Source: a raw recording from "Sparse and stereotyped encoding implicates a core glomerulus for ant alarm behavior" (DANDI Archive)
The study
The authors image odour-evoked calcium responses in the antennal lobe, the brain's first smell centre, of living clonal raider ants (Ooceraea biroi), using alarm pheromones, general odorants and paraffin oil as negative control. They ask how alarm pheromones are represented across glomeruli and how alike this is between individuals.

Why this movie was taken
It is one of many recordings, from the unilateral alarm pheromone set, and was not chosen for what it shows. The worker (91-98 days adult; ObirOrco-QF2, 15xQUAS-GCaMP6s, ie1-DsRed) has GCaMP6s in olfactory sensory neurons, whose axons end in the glomeruli; brightness rises with calcium. 12% 6-methyl-5-hepten-2-one is given from 2.3 to 7.3 s. Right antennal lobe; up is lateral, right is anterior, though the picture may be rotated or mirrored. Left: fluorescence, dim planes brightened. Right: rise over the first two volumes, black 0% or less to white +150%; falls are not shown. Two-photon, 40 volumes, about 1.2 s apart, 0-47.18 s; 0.385 µm per pixel, no scale bar. Maximum projection of 8 of 33 planes (35-140 µm deep, 15 µm apart), so depth is lost and structures between planes may be missed. Sideways movement was cancelled per plane; depth drift and bleaching were not, and movement can cause speckle, patches or bright edges at right.

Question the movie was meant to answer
Does fluorescence in the antennal lobe change around this odour, and if so where, when and for how long?

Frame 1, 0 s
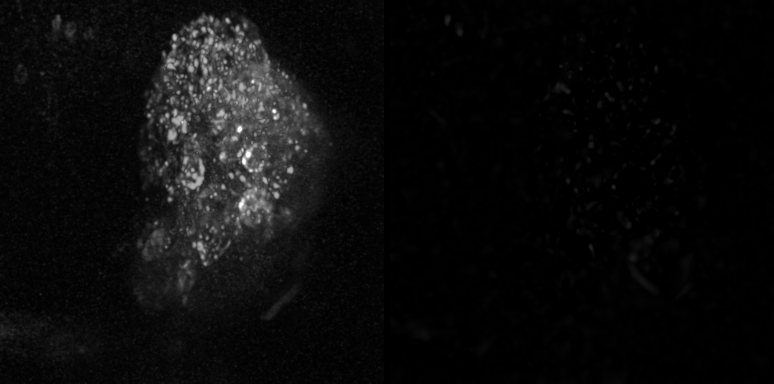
The labelled tissue is the input layer of the ant's right antennal lobe: axons of olfactory sensory neurons arriving from the antenna and ending in glomeruli. In insects, each sensory neuron generally expresses one odorant receptor together with the co-receptor Orco. Neurons sharing a receptor converge on the same glomerulus, where they drive projection neurons and local interneurons, which are unlabelled here. An odorant opens the receptor channels, spikes travel to the axon terminals, and calcium entering there brightens GCaMP6s. The experiment asks which glomeruli 6-methyl-5-hepten-2-one, an alarm compound in other ants, recruits once it arrives at 2.3 s.

The sensory axons are now at rest, before odour. Their uneven fluorescence reflects GCaMP6s level and resting calcium, so a brighter glomerulus is not necessarily a more active one. A few rounded, rim-bright profiles in the middle of the lobe look like single glomeruli outlined by axon terminals, and dimmer ones lie at one end. The many bright puncta are probably axonal swellings or accumulated reporter. No glomerulus-shaped rise appears; the faint specks probably come from noise or slight movement. Because this volume helps define the baseline, near-zero change is expected and cannot exclude steady ongoing firing.

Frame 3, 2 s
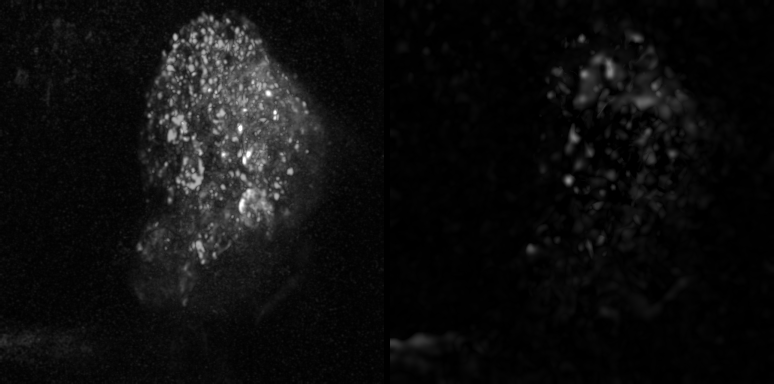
The sensory axons may be starting to respond, but the lobe has also moved, and this volume cannot separate the two. At 1.2 s per volume, it falls about 2.4 s into the recording, right at odour onset. Modest rises now form a few diffuse patches near one end of the lobe, with many small spots elsewhere. The patches are broader than the earlier specks, as would be expected if calcium were entering terminals across a glomerulus.

Against that, the rim-bright glomeruli in mid-lobe have changed outline, a strand beside the lobe has faded, and a band outside the lobe also rises. Receptor activation would not do this, so the tissue has probably shifted in depth, bringing different axons into the imaged planes. The spots are best explained that way, and the patches could be too. A real odour response should persist or grow in the same glomerulus-shaped places while the odour is on.

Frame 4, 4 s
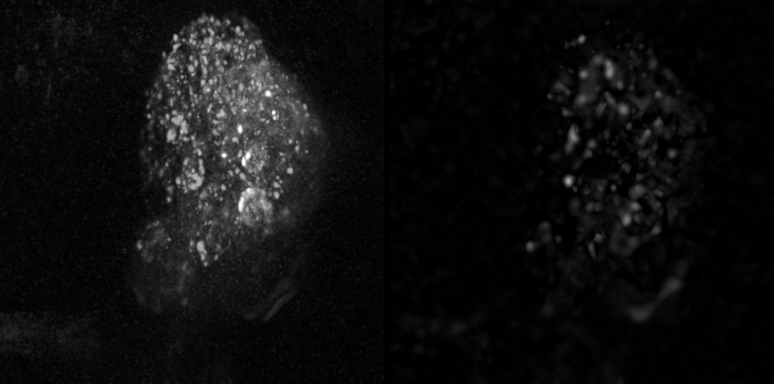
About 1.3 s into the odour, no glomerulus yet shows a convincing calcium response in its sensory axon terminals. Of the diffuse patches seen at odour onset, the broadest has largely faded and only a smaller one beside it persists, at unchanged strength. Receptor neurons driven by continuing odour would be expected to hold or build their terminal calcium over this time, although fast adaptation is possible. The faded patch therefore more likely reflected movement, while the remaining one is still a candidate.

The lobe is still shifting in depth. The larger rim-bright glomerulus is rounder and about 16% brighter than at baseline, while the smaller one has hardly changed. The strand beside the lobe is visible again, and the band outside has dimmed. The strand now exceeds its baseline, so the tissue has probably not settled exactly where it began. New modest rises around the larger rim-bright glomerulus, including a faint ring next to it, could be terminals beginning to respond, but they appeared together with this shift and are no stronger than the motion-related spots.

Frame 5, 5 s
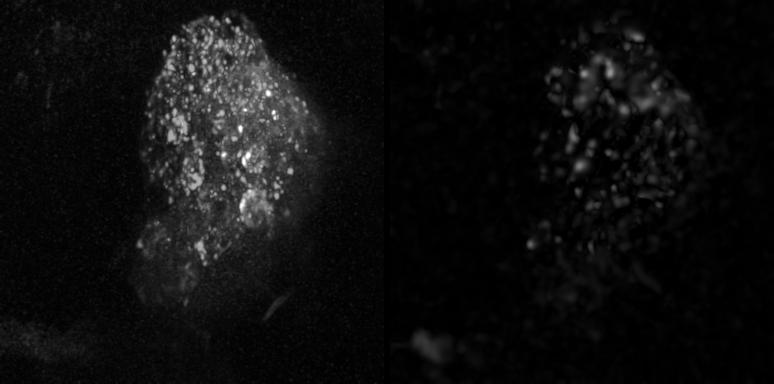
About 2.5 s into the odour, the sensory terminals still show no secure calcium response. The smaller diffuse patch at one end of the lobe persists, but it appeared at nearly full strength in the first volume after odour onset and has barely grown since, and the fluorescence of that territory as a whole has not increased. Terminals filling with calcium under continuing odour would usually brighten over several volumes, so a one-step displacement fits better, though a weak local response is not excluded.

A second, broad rise has strengthened beside it and reaches toward the lobe's edge. That is the extent expected of calcium across one or more glomeruli, but this rise came with renewed movement: the larger rim-bright glomerulus has lost part of its outline, the strand has thinned and lost its rise, and a patch outside the lobe has brightened, much as at odour onset. The faint ring and modest rises around that glomerulus have mostly faded, so they were probably motion rather than early responses. Most of the lobe shows only scattered small spots, and the smaller rim-bright glomerulus stays near its baseline.

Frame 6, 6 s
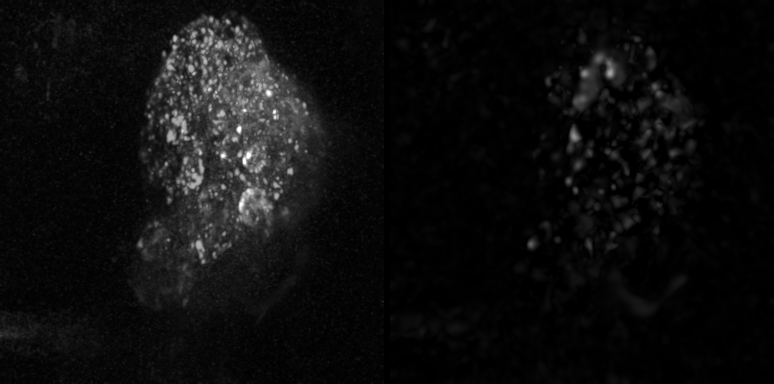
About 3.7 s into the odour, calcium has not risen in any glomerulus's sensory terminals in a way that can be separated from movement. The smaller patch has kept its place and strength while its neighbours changed, and it now stands out as a horseshoe around a core that does not rise. The fluorescence of that territory as a whole is still at baseline, however, so the horseshoe probably marks bright axonal structures lying in slightly different places from the baseline volumes. A weak response in some of its terminals remains possible.

The broad rise beside it has mostly faded, leaving a faint remnant near the lobe's edge. It fell as the larger rim-bright glomerulus regained its outline and the patch outside the lobe disappeared, so it was probably largely motion. The smaller rim-bright glomerulus remains near baseline. The lobe is still unsettled: the strand is fainter and a curved band now rises beside it. Scattered spots elsewhere keep changing and show no further recruited glomerulus.

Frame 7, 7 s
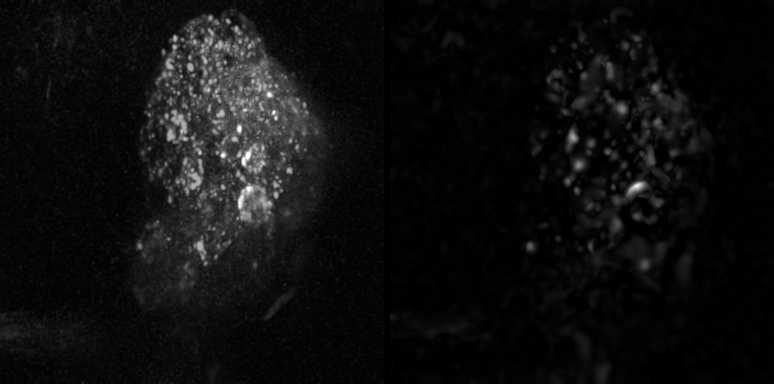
The sensory terminals of the smaller rim-bright glomerulus may be starting to fill with calcium about 5 s into the odour, just as it ends. This glomerulus stayed within about 3% of its baseline through the earlier odour and is now about 10% brighter. The tissue has also moved in this volume, so one volume cannot establish a response. The upper-lobe horseshoe has weakened at the same time, which fits its terminals leaving the imaged planes.

The strongest rise is a thin crescent on the rim of the larger rim-bright glomerulus. That glomerulus has shifted slightly toward the crescent and its rim is sharper, while the rise inside it is broken and patchy. Calcium entering its terminals should brighten more of the glomerulus, so a displaced bright rim explains this better. The strand beside the lobe has also reappeared, the curved band there is gone, and new patches rise outside the lobe, all pointing to motion.

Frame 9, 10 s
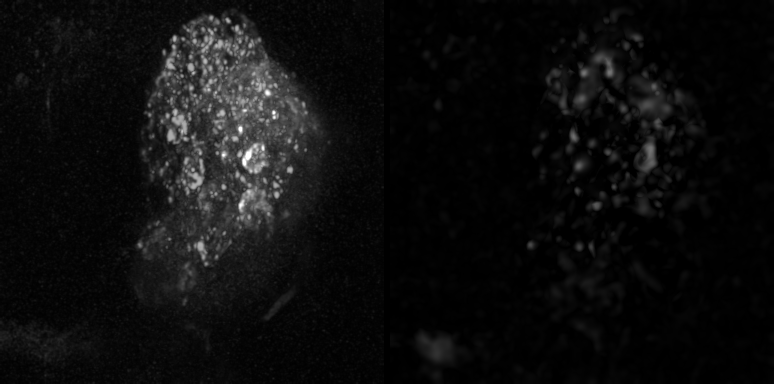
About 2.4 s after the odour ended, calcium is probably rising in the sensory terminals of the smaller rim-bright glomerulus. Its fluorescence has climbed over three volumes to about 21% above baseline, first along one side and now as an incomplete ring, and parts of its rim already visible at baseline brighten in place. The surrounding lobe lies almost as it did at 5 s, when this glomerulus was only about 2% above baseline, so tissue position does not explain the rise well. Slow arrival of the odour at the antenna or slow build-up in the terminals could account for its lateness. A ring is the expected form if sensory axons end mainly in the outer part of the glomerulus, as they do in honeybees (PMC4148592).

The larger rim-bright glomerulus next to it has fallen about 10% below baseline. Its crescent was gone within one volume, faster than GCaMP6s usually fades after a strong response, which supports displacement. Diffuse rises in the upper lobe, including the horseshoe, remain weak without overall brightening there, and a patch outside the lobe has brightened, so movement continues alongside.

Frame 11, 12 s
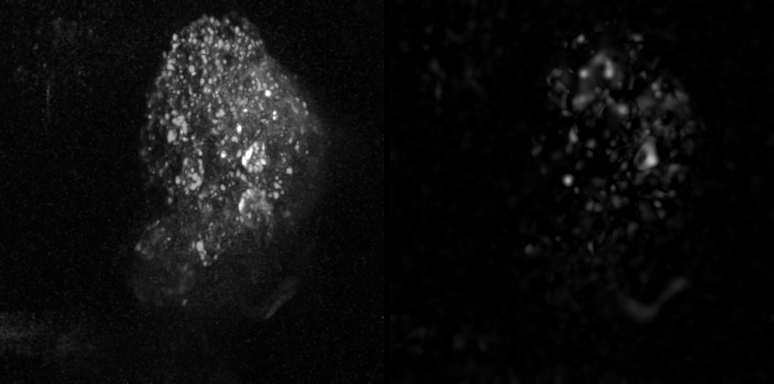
About 4.8 s after the odour ended, calcium probably continues to build in the sensory terminals of the smaller rim-bright glomerulus. Its fluorescence has risen again, to about 27% above baseline, and its ring has strengthened, brightest on one side. Slow depth drift would be expected to change its neighbours too, but the larger rim-bright glomerulus stays slightly below baseline and the lobe as a whole has not brightened. The rise is therefore local to one glomerulus. Slice changes may still contribute to the uneven brightness of its rim.

The upper-lobe horseshoe has returned to the form it had during the odour, without any overall brightening of its territory, while the patch outside the lobe has disappeared. Its weakening and recovery fit movement of the slice. The neighbouring part toward the lobe's edge has broken into weaker patches, so it was probably motion. A compact spot elsewhere is probably one axonal swelling coming into view. The tissue is still unsettled: the curved band beside the strand has risen again.

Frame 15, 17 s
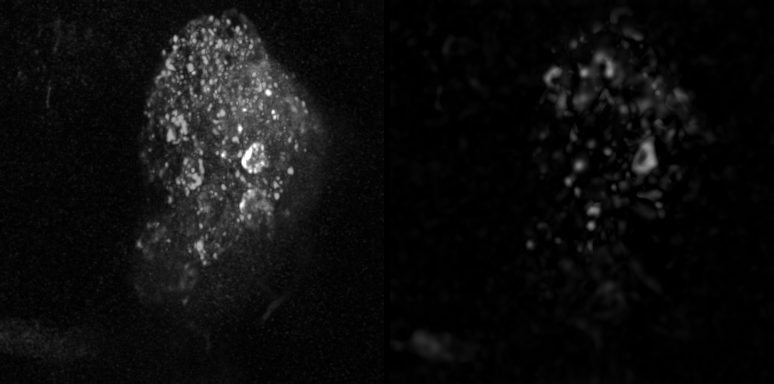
The sensory terminals of the smaller rim-bright glomerulus probably hold raised calcium about 9.6 s after the odour ended. Its rise is slowing, at about 34% above baseline, and now forms a nearly complete, fairly even ring around a core that brightens less, while its own outline has opened into a round, bright rim. The larger glomerulus beside it remains at or below baseline. A smooth, slowing rise in one glomerulus fits slow filling of its terminals better than the abrupt, shared steps that movement produces elsewhere. Continued receptor activation or lingering odour could sustain it, but this recording does not report either.

The upper-lobe horseshoe has kept its place but weakened, most in its lower part, as expected from further drift. A hook-shaped rise beside it, toward the lobe's edge, has strengthened, while the compact spot has dimmed and two new spots have appeared, as expected if different axonal swellings enter the planes. Patches outside the lobe still come and go, so movement continues.

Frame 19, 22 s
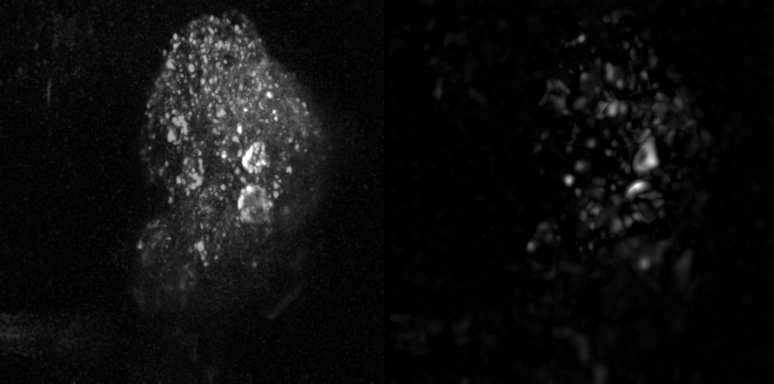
The smaller rim-bright glomerulus keeps raised fluorescence about 14.5 s after the odour ended, and sustained calcium in its sensory terminals is now the better explanation. In the last volume the larger rim-bright glomerulus abruptly regained a round outline and a bright crescent, much like those at odour offset, and the surrounding tissue closely matches that earlier volume. In that position the smaller glomerulus was about 10% above baseline at 7 s and is about 37% above it now, so its brightness has changed with time rather than with the slice.

The crescent's return without odour strengthens the case that both crescents came from displaced tissue. The strand beside the lobe changed shape and new diffuse rises appeared around it, supporting a wider shift. The upper-lobe horseshoe dimmed, strengthened again over two volumes with bright spots and its lower part restored, then broke up during this shift, just as it weakened in the matching position at 7 s. That is how a structure moving in and out of the imaged slice should behave.

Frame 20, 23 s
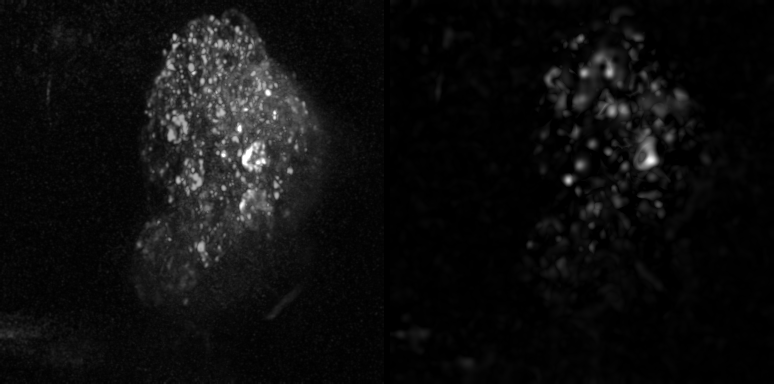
The lobe has shifted back within one volume, about 15.7 s after the odour ended, while the sensory terminals of the smaller rim-bright glomerulus stay about 37% above baseline through both positions. Brightness that survives this shift unchanged supports sustained calcium there rather than a particular slice, although its rim is still brightest on one side.

The larger rim-bright glomerulus has lost most of its round outline and its crescent has vanished with it. This is the second time the crescent has disappeared within one volume, faster than GCaMP6s would normally decay after a strong response. The strand beside the lobe is narrow again and the diffuse rises around it have gone, so the shift is shared by separate structures. In the same step, the upper-lobe horseshoe has reappeared as an arch with bright spots. Its loss and return with tissue position indicate that its visibility depends on which slice is imaged, making spontaneous activity a less necessary explanation, though lasting raised calcium at that depth is not excluded.

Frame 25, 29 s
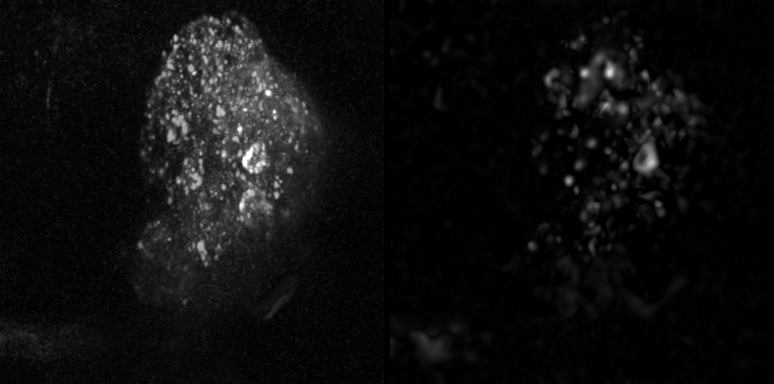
The antennal lobe has settled into a nearly constant pattern about 22 s after the odour ended, with the smaller rim-bright glomerulus still about 34% above baseline. Its ring and darker core have barely changed over five volumes, as expected if calcium in its sensory terminals remains raised, although a slow depth change could add to it. No other glomerulus shows a new rise. The upper-lobe arch kept its shape and bright spots through every volume without overall brightening, which fits different axons lying in the imaged planes.

Small shifts continue. The ring's brighter side and a separate compact spot both weakened and recovered within about two volumes; this shared flicker probably comes from slight displacement rather than firing. The strand beside the lobe disappeared and returned, this time with a curved rise that persisted. The larger rim-bright glomerulus stays about 10% below its baseline, without its crescent.

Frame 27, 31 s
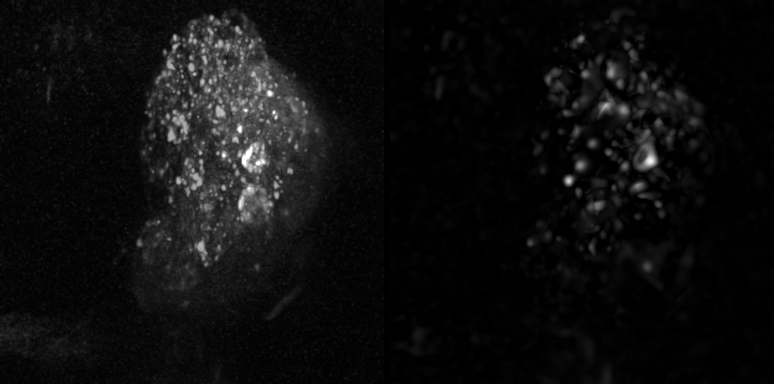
The lobe has shifted again about 24 s after the odour ended, but the smaller rim-bright glomerulus stays about 34% above baseline, consistent with calcium still raised in its sensory terminals. No other glomerulus shows a change that clearly needs a calcium explanation. The upper-lobe arch dimmed over two volumes and has broken into fragments. In the same interval the larger rim-bright glomerulus became rounder, and a small rise appeared on its upper rim. The curved rise beside the strand gave way to a faint spot, and the patch outside the lobe faded. So many separate structures changing together suggest a new slice through the tissue, much as at 22 s. My description of a nearly constant pattern was therefore premature.

Within the smaller glomerulus, one side of the ring brightened within a volume and stayed brighter. That could be terminal activity, but the same side has flickered before, so slight displacement of its bright rim remains likelier for this local change.

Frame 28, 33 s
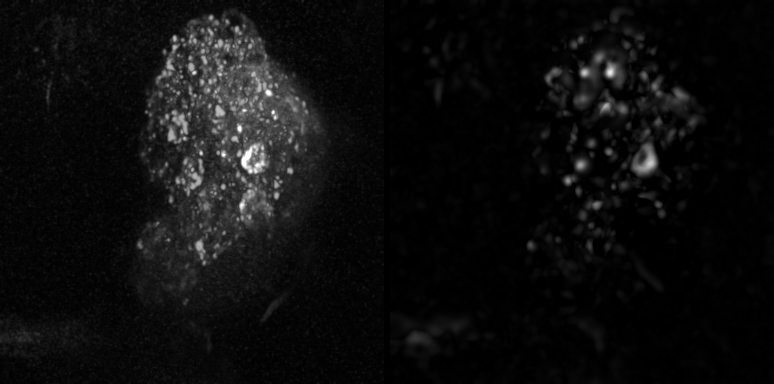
The lobe has shifted back within one volume, about 25 s after the odour ended, and the smaller rim-bright glomerulus again holds its raised fluorescence, about 37% above baseline. Its independence from these shifts supports sustained calcium in its sensory terminals. The larger rim-bright glomerulus has lost much of its round outline and the small rise on its upper rim, while the upper-lobe arch has regained its broad form and bright spots. The strand beside the lobe has changed position and a band outside the lobe has brightened, so the change again extends beyond the terminals. This is the same pairing as at 23 s, which strengthens the view that the arch depends on which slice is imaged.

The smaller glomerulus keeps its darker core, but its brighter side has faded into a smoother, more even ring as its own rim became more open. The side brightening I described as staying was therefore brief and probably reflected displacement, whereas the ring as a whole did not fade with it.

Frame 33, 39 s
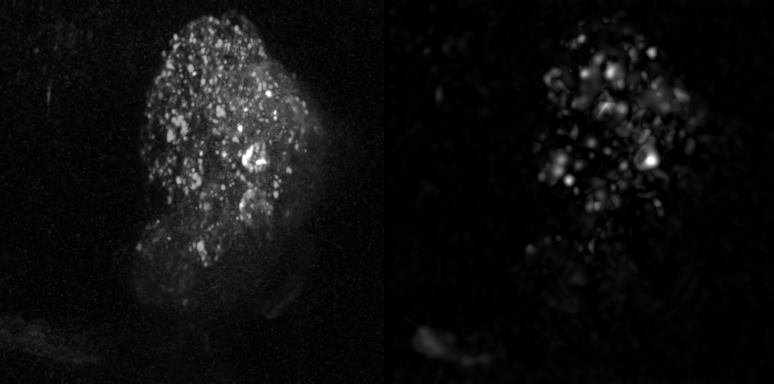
The smaller rim-bright glomerulus is still about a third brighter than baseline about 31 s after the odour ended, so calcium in its sensory terminals probably remains raised, while small tissue shifts continue. One side of its ring brightened, dimmed within a volume, then brightened again into a compact spot as its darker core shrank and its rim reshaped. Displacement probably explains this flicker, since the same side has changed before with movement.

A patchy cluster of rises appeared over about two volumes beside a third, oval rim-bright glomerulus on the other side of mid-lobe, and has strengthened for three volumes. New axonal puncta have come into view there, so slow drift could explain it, but spontaneous firing is possible. It began long after the odour, so nothing ties it to the stimulus. The strand beside the lobe also widened, vanished and partly returned.

The upper-lobe arch and its bright spots persisted throughout, so these shifts are probably small or differ across the lobe. A weak, diffuse rise toward the lobe's edge has just broadened and still needs to persist.

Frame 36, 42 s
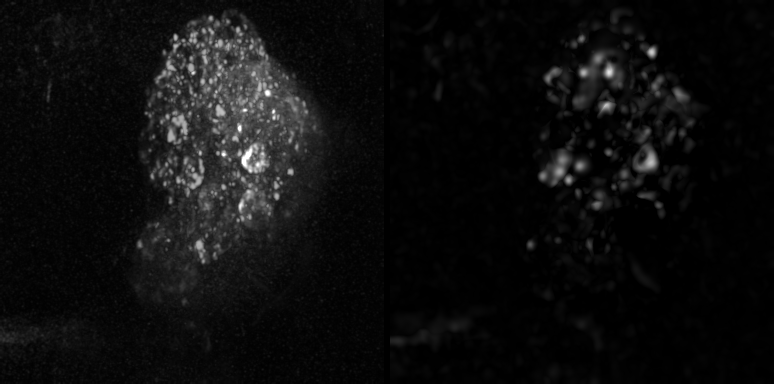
The rise in the smaller rim-bright glomerulus eases to about 27% above baseline about 35 s after the odour ended, as slowly falling calcium in its sensory terminals would predict, while the lobe shifts in small steps. The bright spot on its rim held for one volume, then dimmed over two, leaving a more even ring as the rim became rounder. That reshaping suggests that displacement also contributes, so this interval alone cannot prove decay.

The weak, diffuse rise toward the lobe's edge largely vanished within one volume, together with most of the patch outside the lobe, so it was probably motion.

The cluster beside the oval glomerulus has persisted and become more solid. Local spontaneous activity remains possible, but one neighbouring spot dimmed as another brightened, and the strand beside the lobe has just vanished, leaving a curved rise nearby, so newly imaged axons could equally explain it.

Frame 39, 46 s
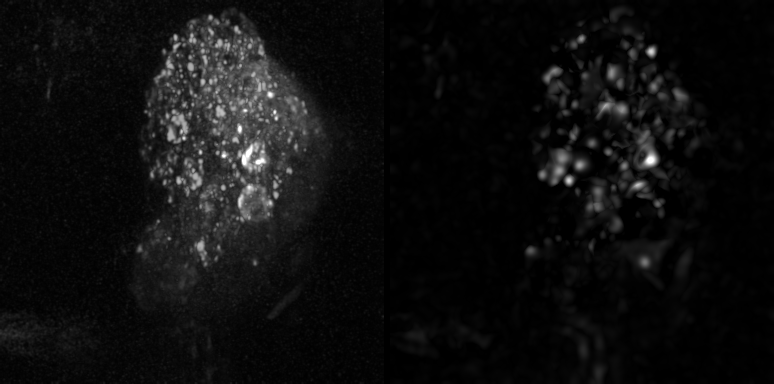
The lobe makes another abrupt shift in the last volume, about 39 s after the odour ended, and the smaller rim-bright glomerulus stays about 32% above baseline through it. The larger rim-bright glomerulus regains a round outline with a crescent on its upper rim, while the upper-lobe arch loses bright spots and breaks up. Diffuse rises appear near the strand beside the lobe, and the patch outside fades. This repeats the pairing at 7 and 22 s, so tissue position explains these changes best. In the same position the smaller glomerulus was about 10% above baseline at 7 s and 37% at 22 s, which is hard to explain by position and supports a lasting calcium rise in its sensory terminals.

The bright side of the smaller glomerulus strengthened, dimmed and strengthened again over three volumes, as the strand appeared, faded and returned. That shared timing favours displacement for this local flicker. The cluster beside the oval glomerulus keeps about the same strength through the shift, so it does not follow these abrupt steps; slow drift or spontaneous firing remains possible.

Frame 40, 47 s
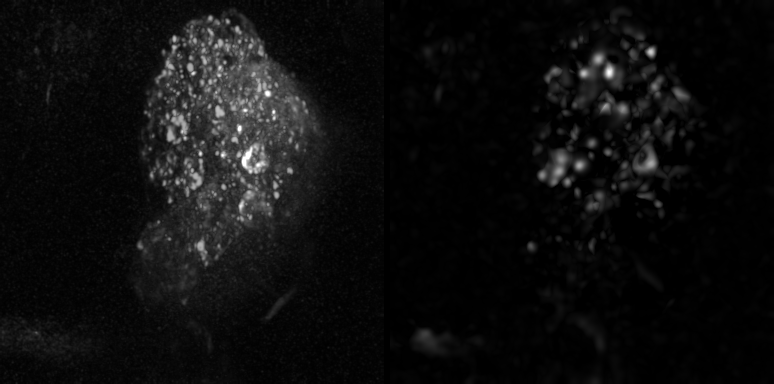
The lobe shifts back within one volume, about 40 s after the odour ended, and the smaller rim-bright glomerulus ends the recording still about 26% above baseline. It has eased from its plateau of about 37% but has not returned to rest, so calcium in its sensory terminals probably remains raised. Part of the fall may be displacement, since its bright side fades quickly in this volume as its own rim opens.

The larger rim-bright glomerulus loses most of its round outline and its crescent, while bright spots return to the upper-lobe arch. The diffuse rises near the strand disappear, and the patch outside the lobe brightens. This is the reverse step seen at 23 and 33 s, so tissue position explains it best. The strand stays clear meanwhile, so its timing is weaker evidence than the reshaped rim for displacement of the bright side.

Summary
Olfactory sensory axons carry receptor-driven spikes from the antenna into glomeruli, where calcium entering their terminals brightens GCaMP6s. Before odour and through most of the pulse, the smaller rim-bright glomerulus stays near baseline. As the odour ends, at about 7 s, it starts to brighten, reaching about 21% above baseline at 10 s and a plateau near 37% at 17–33 s. It then eases to about 26% at 47 s. The larger glomerulus beside it ends below baseline.

The tissue also moves repeatedly. The larger glomerulus gains a rim crescent at 7, 22 and 46 s and loses it by the next volume, and an upper-lobe horseshoe weakens in the same volumes. The horseshoe appears almost at full strength in one step at 2 s, without overall brightening of its territory, so it mostly reflects position. A cluster beside a third, oval glomerulus grows from about 35 s, too late to tie to the odour.

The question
Probably yes, in one glomerulus. The smaller rim-bright glomerulus brightens from about 7 s, plateaus from about 17 s and is still raised at 47 s. Movement explains this poorly: volumes with closely matching surrounding tissue show it near 2% at 5 s but 21% at 10 s, and near 10% at 7 s but 37% at 22 s. A glomerulus at the corresponding position also brightens slowly and lastingly in another recording of this worker with the same odour, and in one of two other workers given it. It does not do so in this worker given 4-methyl-3-heptanone. The other worker's lobe drifted too much to judge. The late start may reflect slow odour arrival; another worker's recording with the stronger 4-methyl-3-heptanone also rises from about 6 s, peaks after the odour and fades slowly.

No broad recruitment appears. Weak responses, or responses between planes, could be missed, slow drift may add to the size of the rise, and there is no paraffin oil trial here.

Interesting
1. The rise outlasts a five-second odour by about 40 s. Lingering odour, prolonged receptor firing or slow calcium clearance could sustain it; fly sensory axons can also show prolonged responses after an odour (PMC5960692). I am fairly confident of the rise, less of its cause. Paraffin oil trials, an odour-concentration recording at the antenna and a calcium-insensitive reference would test it.

2. The rise forms a ring around a core that brightens less (17 and 33 s). Its sensory axons may end mainly in the outer shell, as in honeybees (PMC4148592). I am moderately confident. Labelling sensory axons and projection neurons in fixed brains would show the layering.

3. The lobe seems to return to similar positions, with matching steps at 22–23, 31–33 and 46–47 s. Muscle contraction or haemolymph movement could shift the brain. I am fairly confident of the movement, but its cause is a guess. Faster imaging with recordings of muscle and heart activity, with and without odour, would test this.

